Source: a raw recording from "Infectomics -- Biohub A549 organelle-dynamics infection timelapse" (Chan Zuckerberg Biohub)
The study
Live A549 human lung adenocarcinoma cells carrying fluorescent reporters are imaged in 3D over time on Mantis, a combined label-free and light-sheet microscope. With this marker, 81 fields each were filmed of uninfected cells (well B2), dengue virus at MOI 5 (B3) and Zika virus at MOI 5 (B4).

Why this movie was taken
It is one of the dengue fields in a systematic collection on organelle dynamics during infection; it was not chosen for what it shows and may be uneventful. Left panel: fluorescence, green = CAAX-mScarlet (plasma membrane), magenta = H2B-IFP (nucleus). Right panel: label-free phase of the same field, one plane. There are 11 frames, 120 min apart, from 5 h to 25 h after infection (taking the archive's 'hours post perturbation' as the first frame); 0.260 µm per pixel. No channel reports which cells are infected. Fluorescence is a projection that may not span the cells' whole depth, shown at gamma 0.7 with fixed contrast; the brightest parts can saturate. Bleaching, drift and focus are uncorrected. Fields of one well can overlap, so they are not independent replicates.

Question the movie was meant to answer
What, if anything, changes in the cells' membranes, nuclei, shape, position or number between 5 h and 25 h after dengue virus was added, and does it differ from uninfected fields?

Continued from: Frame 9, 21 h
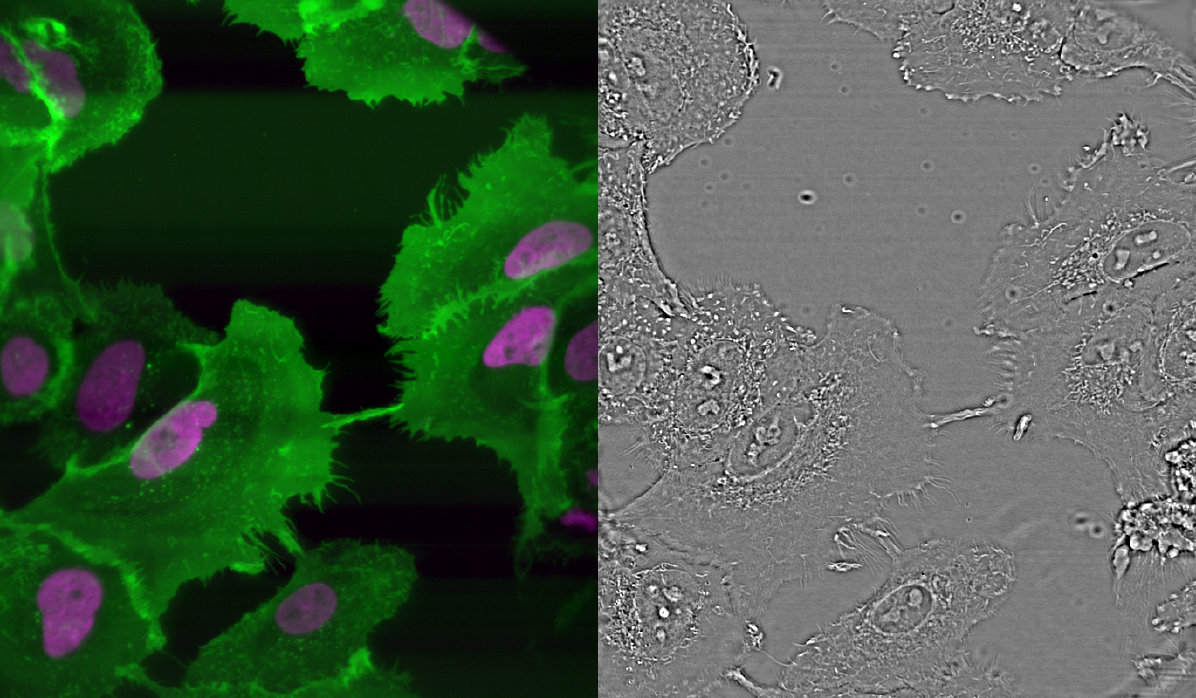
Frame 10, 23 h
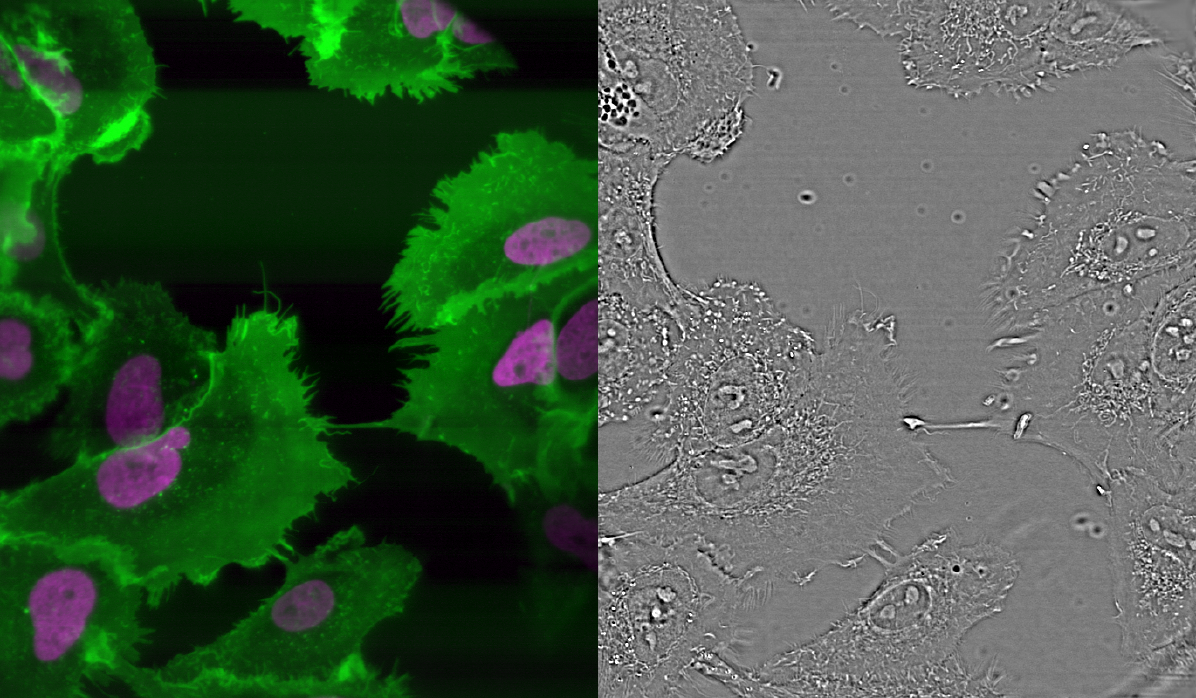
The islands are still tied together by the single tether, now thinner and straight, so the contact is failing more slowly than 21 h suggested. Around it both sides keep withdrawing: the daughters' facing edges are combed into retraction fibres, and the budded cell's upper lamella has folded back, leaving long, loose fibres. That cell has advanced its lower-right edge by roughly 5 µm, while its nucleus moved about 12 µm the other way, abutting its neighbour's. The bud again sits on a distinct neck, so its fading at 21 h was probably orientation.

At the lower-right edge, the blebbing bodies have gone, and a flat cell with an interphase nucleus and nucleoli lies there. This supports mitotic exit over death, although the second daughter is not in view and a neighbour could have moved in.

The upper-left cell has formed a CAAX-rich ruffle. Across its boundary, the adjoining cell at the field edge has filled with phase-dark vacuoles. These are probably macropinosomes or swollen endosomes; flaviviruses can induce vacuoles, but a similar cluster appears at this time in an uninfected field of the experiment, so they are not a sign of infection by themselves.

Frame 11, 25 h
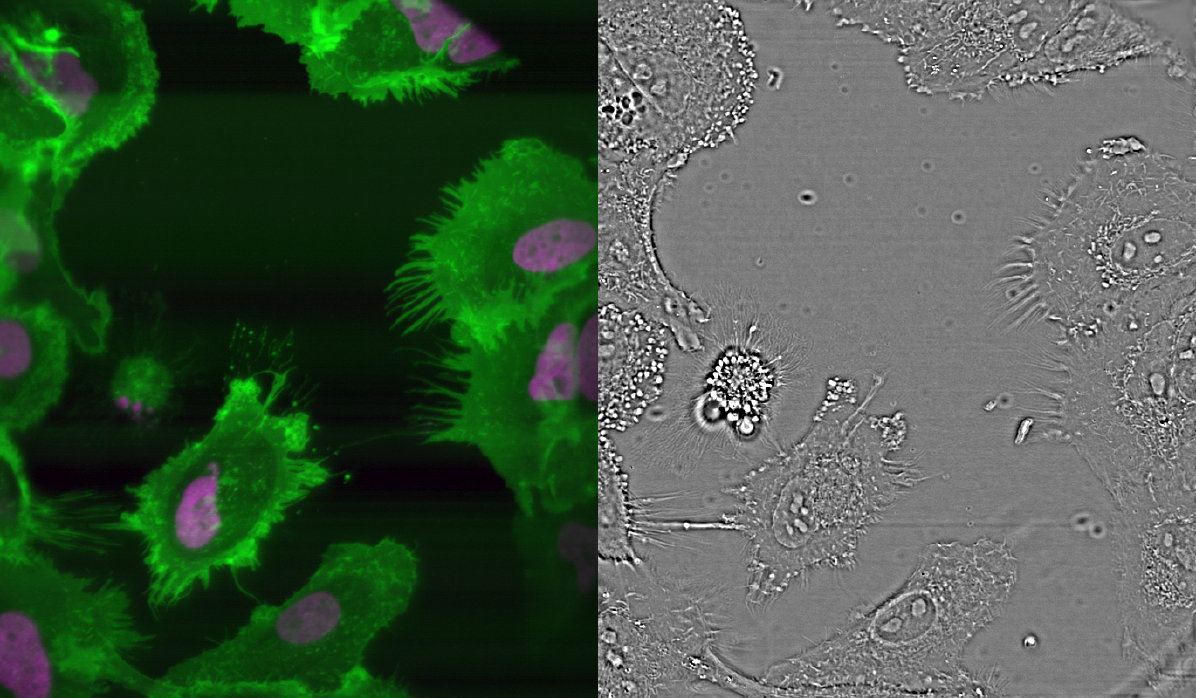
The neighbour that abutted the budded cell has died, almost certainly by apoptosis: its smooth interphase nucleus at 23 h is now several small H2B-bright bodies in a shrunken, refractile, blebbed cell ringed by retraction fibres. Separate round fragments fit nuclear breakup better than mitosis. Caspase-driven chromatin cleavage and actomyosin contraction probably underlie this. Dengue can trigger apoptosis, but stress, light damage or spontaneous death could too, and one death cannot name the cause.

The budded cell has lost most of its spread area, leaving beaded membrane remnants and fibres where its lamella lay. Its nucleus has moved about 18 µm away from the dying cell, and it is now isolated from its left-hand neighbours except for fibres; the tether to the daughters is reduced to, at most, a faint thread. Its nucleus is smaller in outline but intact, with the bud on a narrow stalk, so it is contracting, not visibly dying. Lost anchorage may explain this, though the daughters and left-hand cells also withdrew.

A left-edge cell beside the dead one is now crowded with refractile round bodies, and the upper-left cell has lost its ruffle but gained a beaded margin. The vacuoles in the cell adjoining it persist, fewer, so they are not merely a brief burst of macropinocytosis.

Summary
A549 cells crawl by extending actin-driven protrusions, gripping the substrate and pulling their bodies forward; contacts and contractility decide whether they stay joined. Here CAAX followed membranes and H2B followed chromatin while any dengue replication stayed hidden. From 5 to 11 h, cells pushed into bare ground, and the large right-hand cell almost certainly divided between 7 and 9 h, its daughters respreading and resuming interphase by 11 h. At 13 h the lower daughter reached the budded cell, and by 15 h they shared a broad, interdigitated contact. A hole opened beside it at 17 h, one tether remained at 21 h, and at most a thread was left at 25 h, probably because contractility outpulled weak adhesion. At 21 h a cell at the lower-right edge was most likely in late mitosis. By 25 h the budded cell had lost most of its spread area, the daughters' facing edges were combed into retraction fibres, and the budded cell's upper neighbour had died, almost certainly by apoptosis. The elongated cell moved only about 5 µm throughout.

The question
The movie answers this partly. It shows that membranes, shape and position changed: advance and bridging (11 to 15 h), then withdrawal (21 to 25 h). Cell cover rose from roughly 37% to 65% of the field by 15 h, held, and fell to 59% at 25 h. Nuclei bent, rotated and recovered; one near-certain division (7 to 9 h) added a cell, a second was probable at the edge (21 h), and one death (23 to 25 h) removed one. Cells crossing the field edges prevent a reliable net count. In three uninfected fields, cells also ruffled, divided and had lobed or budded nuclei, but their cover kept rising to 25 h and no clear apoptotic body was recognised. Another dengue field looked confluent until 23 h, then had at least two blebbing, apparently dying cells and new gaps at 25 h. Late withdrawal and death may therefore be commoner with dengue, but few fields were compared, their densities differ, fields of a well are not independent and infection is unmarked. Light stress, medium depletion or ordinary contact loss could contribute. Most cells here still looked viable at 25 h.

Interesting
1. One nucleus kept a chromatin-containing bud from 7 to 25 h, through migration and changes in orientation. It could reflect an earlier missegregated chromosome or a weak lamina. I am confident it persisted, but unsure of its cause; uninfected cells carry similar buds, so dengue is not needed. Lamin and DNA-damage markers, with tracking through the next mitosis, would test this.

2. Both islands withdrew late, although the daughters were far from the dying cell, while uninfected fields kept closing their gaps. This may mean a shared fall in adhesion or rise in contractility. I am confident of withdrawal, not of a common cause. Compare edge speeds across many uninfected and dengue fields, add paxillin or RhoA reporters, and test ROCK inhibition.

3. At 25 h a left-edge cell near the dead one is packed with refractile, round bodies while its visible H2B remains interphase-like. These could be lipid droplets, vesicles or surface blebs, perhaps from stress. Confidence is low. Lipid and annexin V staining, with dengue NS3 or dsRNA labelling, would separate these and identify infection.

